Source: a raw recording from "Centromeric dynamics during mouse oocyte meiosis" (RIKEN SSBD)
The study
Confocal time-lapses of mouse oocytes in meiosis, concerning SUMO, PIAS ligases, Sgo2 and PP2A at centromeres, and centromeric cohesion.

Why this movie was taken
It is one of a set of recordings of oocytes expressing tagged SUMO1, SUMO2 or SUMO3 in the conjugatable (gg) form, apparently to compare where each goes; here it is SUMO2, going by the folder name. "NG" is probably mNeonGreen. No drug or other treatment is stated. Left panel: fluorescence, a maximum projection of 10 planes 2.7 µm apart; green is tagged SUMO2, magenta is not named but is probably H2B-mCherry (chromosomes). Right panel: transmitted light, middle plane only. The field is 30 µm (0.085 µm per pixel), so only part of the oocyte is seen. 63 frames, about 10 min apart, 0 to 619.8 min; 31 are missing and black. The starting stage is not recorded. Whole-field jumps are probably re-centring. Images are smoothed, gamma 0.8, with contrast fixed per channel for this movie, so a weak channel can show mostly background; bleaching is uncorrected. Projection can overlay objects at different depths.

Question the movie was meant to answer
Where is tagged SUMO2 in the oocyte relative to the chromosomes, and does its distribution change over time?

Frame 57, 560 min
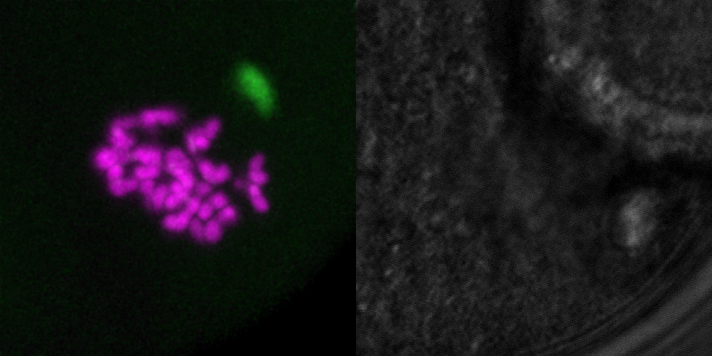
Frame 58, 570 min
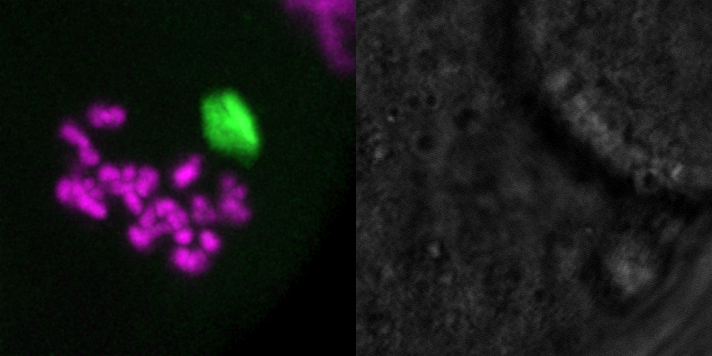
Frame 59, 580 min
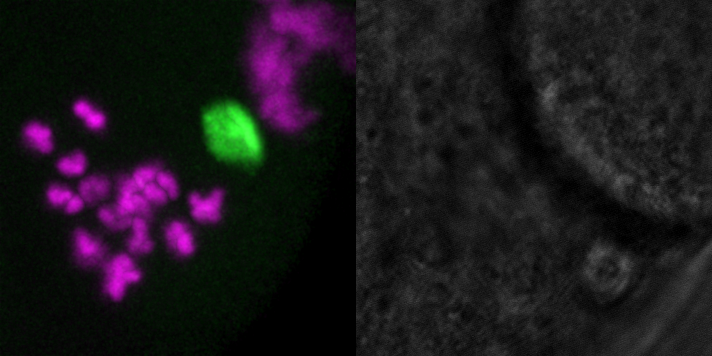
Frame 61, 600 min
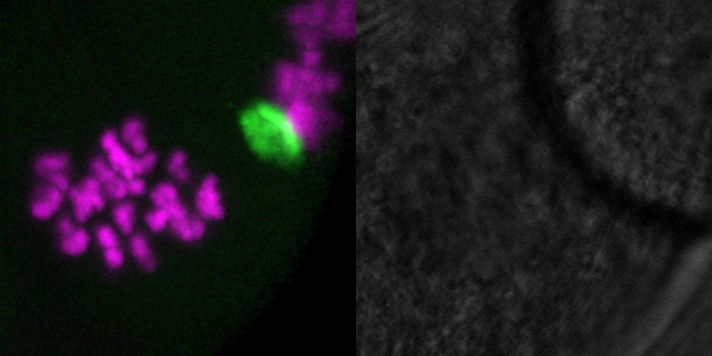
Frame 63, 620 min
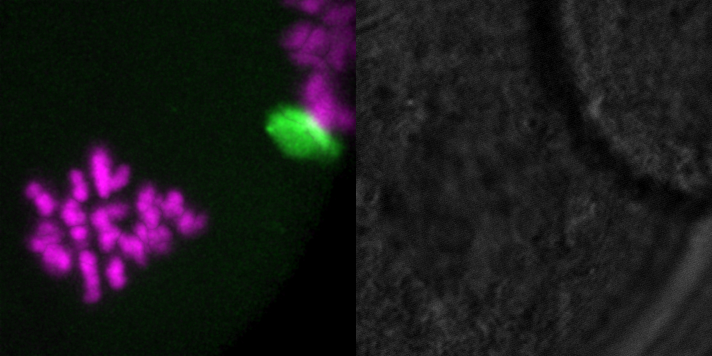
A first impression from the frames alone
A large, polarised SUMO2-rich body at the division boundary, with a bright edge facing the polar body and internal streaks. Frames: an H2B-free body several µm across is visible from 560 min and is by far the strongest SUMO2-channel signal after nuclear breakdown. It has a bright straight edge toward the polar body, a broader dimmer portion on the oocyte side, and streaks inside. It moves with the polar body margin while the dyads move away. Established: mouse oocytes keep a persistent meiotic midbody with MKLP1. Inference: SUMO2 may mark a midbody or an associated cap-like assembly on the egg side; the asymmetry is what makes it more than a generic midbody signal. It could also be aggregated tagged protein or autofluorescence.

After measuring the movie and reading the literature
Tagged SUMO builds up in a lopsided midbody
After a mouse oocyte separates its chromosomes for the first time, a tagged form of the small protein SUMO builds up at the boundary with the new polar body, usually brightest toward the polar body, where an uneven oocyte midbody is already known to form.

When a mouse oocyte completes its first division, the egg and the small polar body stay joined by a midbody. No midbody marker, non-conjugatable SUMO, uninjected oocyte or single-plane data were available, so the identity of the structure below is inferred.

The strongest tagged-SUMO2 signal after nuclear breakdown is not on chromosomes but on one compact body, about 6 x 4 µm, between the two chromosome sets. It is in 6 of 6 readable frames from 560 to 620 min, and the egg's dyads move away from it, from 10 to 18 µm. A similar body is in 5 of 5 oocytes in which a readable frame shows the site: three SUMO2, one SUMO3 and one SUMO1. A sixth movie cannot test it.

The first reader's polarity holds for the brightest part. In 5 of 5 frames with the polar-body chromosomes in view, the brightest tenth lies 0.7-0.9 µm toward them. It is clear in three oocytes (main, L12, L25) and weak in a fourth (L9). Several results limit this: the weighted centre moves by less than 0.2 µm, the strong main-movie frames are clipped, and among unclipped frames only L12 is clearly polarised; the faintest L25 frame shows none. Maximum projection of 2.7 µm planes could create or distort such a band, but not easily on the same side in oocytes lying in different directions. Weak red follows green, so "H2B-free" is not strict.

In the two oocytes followed at the boundary the body grows over tens of minutes. At wide anaphase there is no body on the midzone in three SUMO2/3 oocytes, one frame each, by a test that does find the faint early body. A SUMO1 oocyte earlier in anaphase shows a diffuse excess, so late loading is claimed for SUMO2/3 only.

A midbody explains site, timing and size. Its asymmetry, which the first reader thought exceeded a generic midbody, matches published anatomy: mouse oocyte midbodies have a cap protruding toward the polar body and unequal microtubule bundles (PMC10654508). An extra egg-side assembly is not needed. The band lasts longer than the published cap, so ring or core may contribute. Aggregation fits poorly; passively held SUMO is not excluded.

SUMO at somatic midbodies is already in print (PMC7390632, PMC9913629), and antibody staining found SUMO-2/3 off the mouse anaphase I midzone (PMC11496499). The likely source paper (Ding et al. 2018, identified) could not be read, and its Figure 1E may show this body. What may be new is SUMO, late and polarised, in the oocyte midbody: a real, repeatable new case of a known kind.

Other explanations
1. Aggregate of overexpressed tagged protein, about 6%. For: expression is exogenous and cytoplasmic green rises late. Against: same site, stage and similar size in 5 of 5 testable oocytes and with SUMO1, 2 and 3.
2. Autofluorescence or debris, under 3%. For: no uninjected control. Against: it rises from near background over tens of minutes in view, with only weak red at a fixed fraction of green.
3. Unconjugated SUMO passively held in the dense midbody, about 20%, as a sub-case of the midbody reading. For: no non-conjugatable control. Against: strong enrichment and an internal band. Not excluded.
4. Asymmetry produced by projection, tilt, uneven thickness or clipping, about 20%. For: 2.7 µm planes, maximum projection, most strong cases clipped, small weighted offset. Against: same side in 3 oocytes lying in different directions, and in unclipped L12 frames.
5. A separate egg-side cap distinct from the midbody, about 3%. For: the broad egg-side part. Against: the known midbody already has egg-side microtubules and a polar-body-facing cap.

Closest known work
Nearest: PMC10654508 (opened, passages read), the mouse oocyte meiotic midbody with MKLP1/RACGAP1 ring and cap protruding toward the polar body. Same cell, stage, place and polarity. Differs: no SUMO passage was found; MKLP1 is on the midzone from anaphase onset, whereas SUMO2/3 showed no body there at wide anaphase. Left as new: SUMO in this structure, its late build-up and its polarity.
PMC7390632 (opened, passages read): states that SUMO accumulates at the midbody in cytokinesis and that SUMO on KIF4A promotes abscission in human somatic cells. Same kind of localisation; different cell, no polarity in the passages read.
PMC9913629 (opened, passages read): human mitotic cells; SUMO2 and PIAS3 have midbody fractions, but Aurora B-SUMO products are nearly absent there.
PMC11496499 (opened, passages read): mouse oocytes, endogenous SUMO-2/3 on chromosomes at anaphase I and not on the midzone; agrees on the midzone, but telophase I was not among its listed stages, and chromosomal SUMO is not evident in these movies.
PMC4616058 (opened, passages read): SENP3 in mouse oocytes; no midbody passage found.
PMC6679583 (opened, passages read): SUMO between separating chromosomes in early anaphase in C. elegans oocytes; earlier stage, different structure.

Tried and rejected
Sudden onset at frame 57: not measurable, since the body may have been out of view; growth taken from L12 and L25. Midzone before the body: at sets 23.5-25.8 µm apart, box against flanking cytoplasm was 8.8/7.3 (main 48), 9.5/8.0 (L12 44) and 5.1/5.3 (L25 48), with no peak (p99 12.0/12.9, 12.6/12.1, 7.8/7.7); the same test finds the faint body in L25 frame 50 (p99 26.4/9.1) and L12 frame 47 (86.8/11.8). Against late loading in general: SUMO1 L6 frame 46, sets 13.1 µm apart, shows 40.9/28.4, a diffuse excess, so the claim is kept to the three SUMO2/3 oocytes. One frame per oocyte; a weak diffuse excess of 1.5 levels in two of them is not excluded. Strictly H2B-free: not kept. SUMO1 L2 as a negative: rejected. Disappearance in late L12 and L25 frames: not interpreted, as the field follows the egg chromosomes. A separate egg-side cap: not kept.

